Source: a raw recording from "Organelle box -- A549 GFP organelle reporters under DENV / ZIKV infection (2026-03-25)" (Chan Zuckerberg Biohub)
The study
Live A549 human lung adenocarcinoma cells, each well carrying one GFP-tagged organelle marker (NPM1, H2BC21, ACTB, SLC3A2 or G3BP1), were imaged in 3D every 6 h on a spinning-disk confocal, in two uninfected wells, one Dengue virus well and one Zika virus well.

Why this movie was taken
It is one of eight Zika fields with the ACTB marker, all from well D3; it was not chosen for what it shows and may be uneventful. Fields of one well may overlap and are not independent replicates. Left: GFP-tagged ACTB (actin cytoskeleton marker), a maximum projection that may not span the cells' whole depth, gamma 0.7, fixed contrast; the brightest parts can saturate. Right: label-free phase of the same field, one plane. There are only 4 frames, at 0, 6, 12 and 18 h after the first; filming began a few hours after virus was added, exact time and dose not given. 0.353 µm per pixel. No channel reports which cells are infected. Cells can move, divide or detach unseen between frames. Bleaching, drift and focus were not corrected.

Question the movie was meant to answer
Do GFP-ACTB signal, cell shape, cell number or phase appearance change over 18 h in the Zika-treated well, and how does this compare with the uninfected and Dengue wells?

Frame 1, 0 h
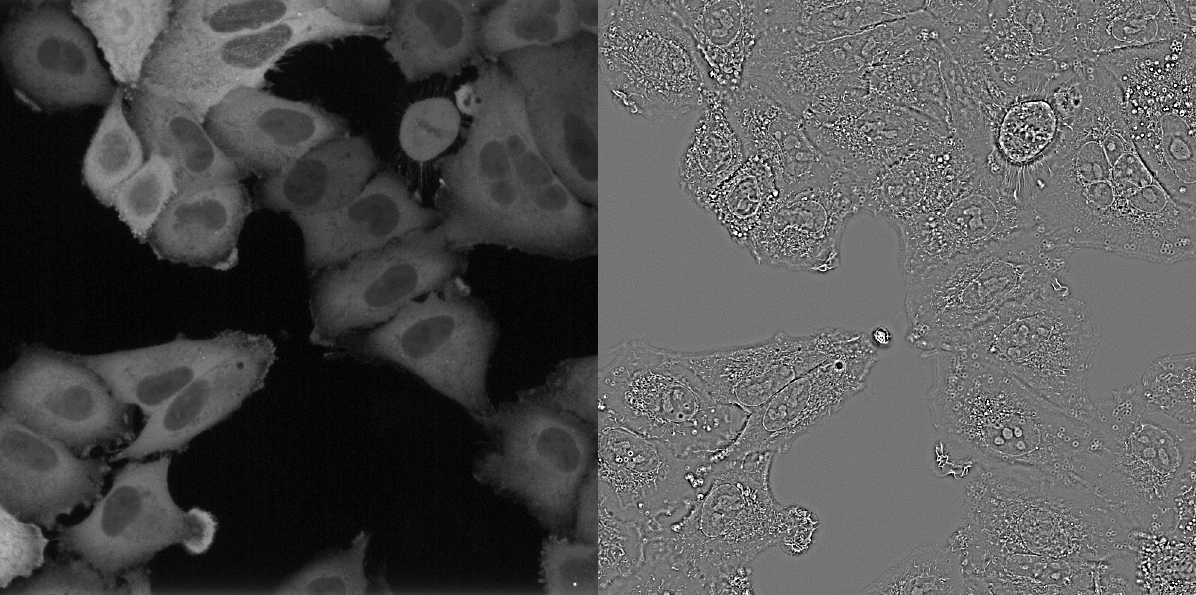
These A549 lung carcinoma cells carry GFP-tagged β-actin, which exchanges between soluble monomers and filaments that support the cortex, push out edges and anchor the cells. The experiment asks whether Zika exposure alters this system. In other work, flaviviruses replicate on remodelled ER membranes and can reorganise the cytoskeleton, with overt cell damage usually coming late, but nothing here identifies which cells are infected.

At this first time point the cells are mostly spread, attached and proliferating. ACTB-GFP is largely diffuse in the cytoplasm and weaker in nuclei, with few distinct stress fibres; soluble actin and the projection could both mask fine filaments. Small ruffles and spikes at free margins suggest active edge assembly, and one cell on the lower left concentrates ACTB-GFP in a bright crescent-shaped ruffle, roughly 12 µm across, at the tip of a protrusion into the gap. One rounded cell is in metaphase: its aligned chromosomes exclude GFP as a dark bar, and retraction fibres tether it to the substrate. Another large cell has about five nuclei or nuclear lobes, probably from an earlier division error, common enough in cancer lines not to imply infection.

Phase shows spread cells where GFP is nearly absent, so some dark regions hold low- or non-expressing cells; others are truly open. Expression also varies widely between neighbours. Some cells contain many granules or vesicles, and a few compact, rough bodies may be blebs or debris. None is specific to Zika.

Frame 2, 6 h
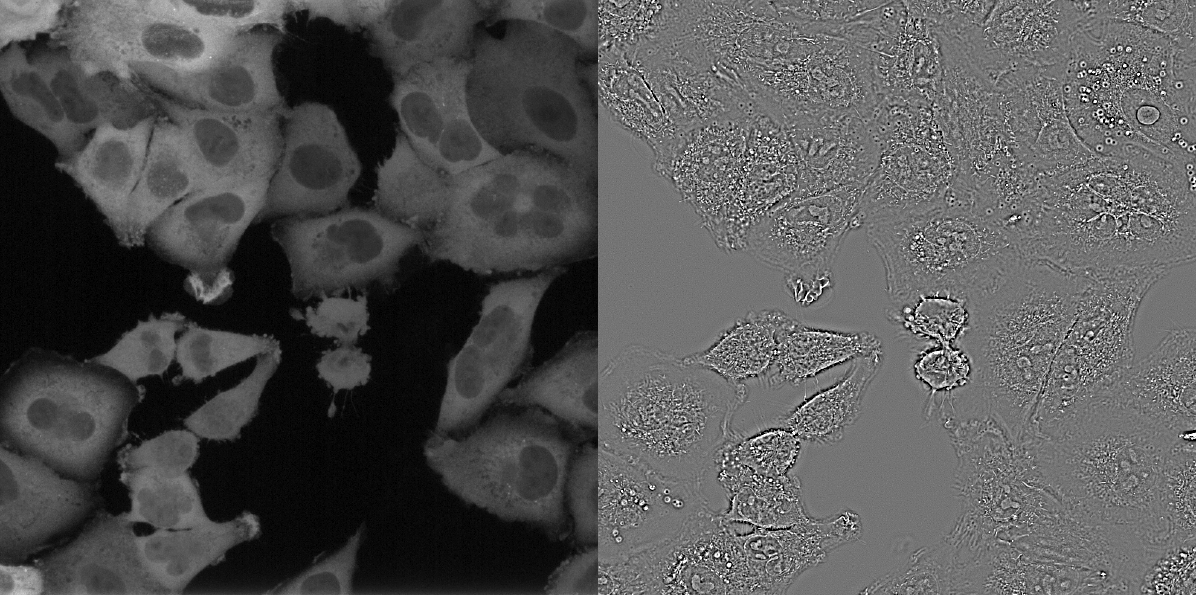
The population keeps dividing and moving, with no field-wide actin collapse. In the central gap, two small rounded cells sit end to end, joined by a narrow neck, most likely daughters in late cytokinesis. An actomyosin ring has probably already pinched them apart, while their knobbly margins and retraction fibres suggest blebbing cortex beginning to respread. This is not the earlier metaphase cell. Where that cell stood, two nuclei now lie side by side in well-spread cytoplasm with no clear border between them in ACTB-GFP. They are probably its products, either two closely joined daughters or one cell whose cytokinesis failed.

On the lower left, several small, compact cells occupy the area where two larger spread cells lay, which fits recent divisions, though migration could contribute. One cell at the gap's edge concentrates ACTB-GFP in a folded ruffle, consistent with local actin assembly, although overlapping membrane also raises signal in a projection. A smaller ruffle is again present where the lower-left cell had its bright crescent.

The multinucleated cell remains well spread, its nuclei now ringed around a spot rich in ACTB-GFP, so that abnormality is not quickly lethal. The spot could be centrosome-associated actin or simply thicker cytoplasm. A vesicle-rich cell persists at the upper right, its large droplets or vacuoles still nonspecific. Nothing yet points to Zika.

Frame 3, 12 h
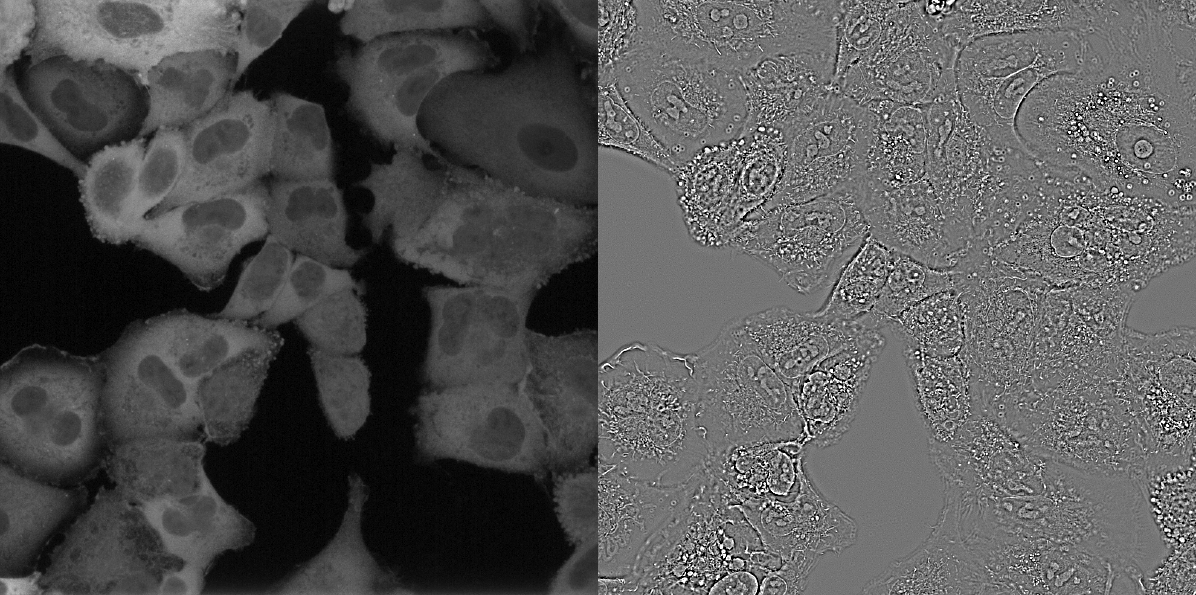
The cells are respreading after division and narrowing the central gap, so adhesion and edge-driven motility still work, but a few on the lower left show the first marked internal change. Where the cytokinetic pair sat, two smoother, elongated cells now lie end to end, most likely those daughters. Their cortex has probably relaxed and made new substrate contacts; their nuclei show poorly against ACTB-GFP, perhaps because they remain thick. Two more small cells beside them complete a bridge across the gap, but division and migration are both possible origins.

Some of the compact cells on the lower left have broadened. The folded ruffle at the gap's edge is gone, leaving its apparent owner with a thin edge, and the lower-left cell's ruffle is absent too, as expected of short-lived actin assembly.

The dim, vesicle-rich cell has pushed its free edge about 17 µm over or against its neighbours while its nucleus hardly moved, arguing against imminent death.

Two of the compact lower-left cells have stayed small. Their nuclei stand out in phase as sharply rimmed ovals among coarse granules yet barely contrast with the cytoplasm in ACTB-GFP. A larger cell below them is mottled, with GFP-poor patches that match smooth, rounded areas in phase, so membrane-bound space has probably begun to swell there. In other work Zika infection opens large ER-derived vacuoles (PMC6971992), but stress or overlapping cells could look similar, and this field alone cannot assign the cause.

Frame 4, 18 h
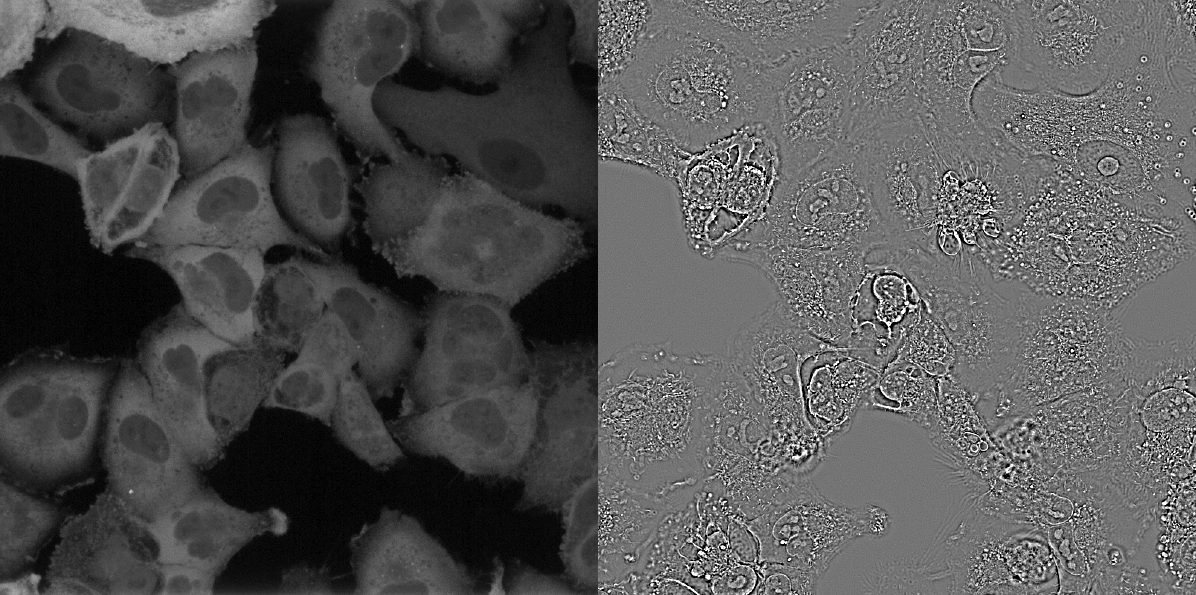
Several cells are now undergoing marked internal swelling while most neighbours keep spreading and migrating. In the adjoining pair on the left, granular in phase but without large vacuoles at 12 h, smooth compartments that exclude ACTB-GFP have opened beside the nuclei. Actin signal now looks brightest at their rim and shared border, but those borders are no brighter than the pair's cytoplasm was before (about a quarter dimmer). The rim therefore stands out mainly because vacuoles have displaced cytoplasm from the interior, with no sign of a net gain of cortical actin. A small cell in the central bridge and two compact cells below it have the same GFP-poor space, smooth in phase and curved around a sharply outlined, often displaced nucleus. One of these is probably a compact cell already altered at 12 h. The mottled lower-left cell persists with clear GFP-poor pockets.

Zika infection causes ER-derived vacuolation in other cells (PMC6971992), so this strengthens the suspicion raised at 12 h. Dilated endosomes or general stress could look similar, and nothing here marks infection.

Two signs of death accompany the swelling. Right of the centre, a cell nearly lacking GFP, flat or absent there at 12 h, has become a cluster of rounded blebs ringed by retraction fibres. On the lower left, the other compact cell with a sharply rimmed nucleus can no longer be found; an out-of-focus clump lies near its place, so it may have died and detached. Elsewhere actin is still diffuse, the lower-left ruffle has returned, the multinucleated cell remains spread, and cells continue to fill the central gap, so any damage is confined to individual cells.

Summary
A549 cells use β-actin to support the cortex, assemble edges, round up, and split at division, and all of these kept working in most cells for 18 h. At 0 h the cells were mostly spread, with diffuse ACTB-GFP, edge spikes, one bright ruffle, and one metaphase cell held by retraction fibres. By 6 h two nuclei lay side by side in spread cytoplasm where that cell had stood, and two blebbing cells joined by a neck were probably completing cytokinesis. By 12 h the likely daughters had smoothed and elongated, ruffles had come and gone, and small cells bridged the central gap, by division, migration or both. Three lower-left cells had changed: two stayed compact with sharply rimmed nuclei, and one was mottled with GFP-poor patches. By 18 h neighbours had filled more of the gap, while an adjoining pair on the left and about three small central cells held large GFP-poor spaces, smooth in phase, beside their nuclei. One low-GFP cell had become a blebbing cluster, and one altered compact cell was no longer found. Damage stayed local.

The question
Partly. Within this field, ACTB-GFP remained mostly diffuse, with no collapse or obvious stress-fibre gain. The apparent rim enrichment in the left pair at 18 h is relative: the interior emptied, while the rim did not rise above the pair's earlier cytoplasmic level. Shape changed mainly through division, respreading and migration; GFP-positive cells covered about 61% of the field at 0 h and 76% at 18 h. Cell number showed no net loss, apart from one or two probable deaths, but cells crossing the frame and low-GFP cells prevent a reliable count. Phase changed most, from 12 h, with vacuole-like spaces marked at 18 h.

Other wells were sampled only lightly. Three uninfected fields also spread (for example 42% to 64%) and kept dividing, without comparable large GFP-poor spaces at 18 h, though focus was poor in some frames. A second Zika field showed similar spaces and blebbing bodies by 18 h. One Dengue field stayed mostly healthy but had a honeycombed, vacuole-filled cell and a couple with clear spaces at 18 h. The change therefore looks more like virus exposure than routine culture, and not exclusive to Zika. One well per virus, overlapping fields and unmarked infection leave the cause unproven.

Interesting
1. The left pair changed together between 12 and 18 h. They could be sisters sharing an infection or stress, or neighbours infected locally. Their matching change is fairly clear; its cause is a guess. In other work Zika vacuoles come from the ER (PMC6971992). Lineage imaging every few minutes, then staining for viral envelope protein, ER and endosomes, would separate these.

2. A cell with about five nuclei or nuclear lobes stayed spread throughout, its nuclei ringed around a spot rich in ACTB-GFP at 6 h, with a similar spot at 18 h. It probably arose from failed division before filming, and the spot may mark clustered centrosomes with associated actin, or just thick cytoplasm. Persistence is likely, origin uncertain. Binucleate cells also occur in the uninfected wells, so infection need not be involved. DNA and centrosome staining, and its frequency in parental cells, would test whether ACTB tagging contributes.

3. The dim upper-right cell kept round droplets, perhaps fewer in the imaged plane by 18 h, while spreading widely. They may be lipid stores or endosomes, possibly in a senescent cell, and were present at 0 h, so late viral damage is a poor explanation. I am confident they persist, not what they are. Lipid and lysosome dyes plus a senescence assay would tell.

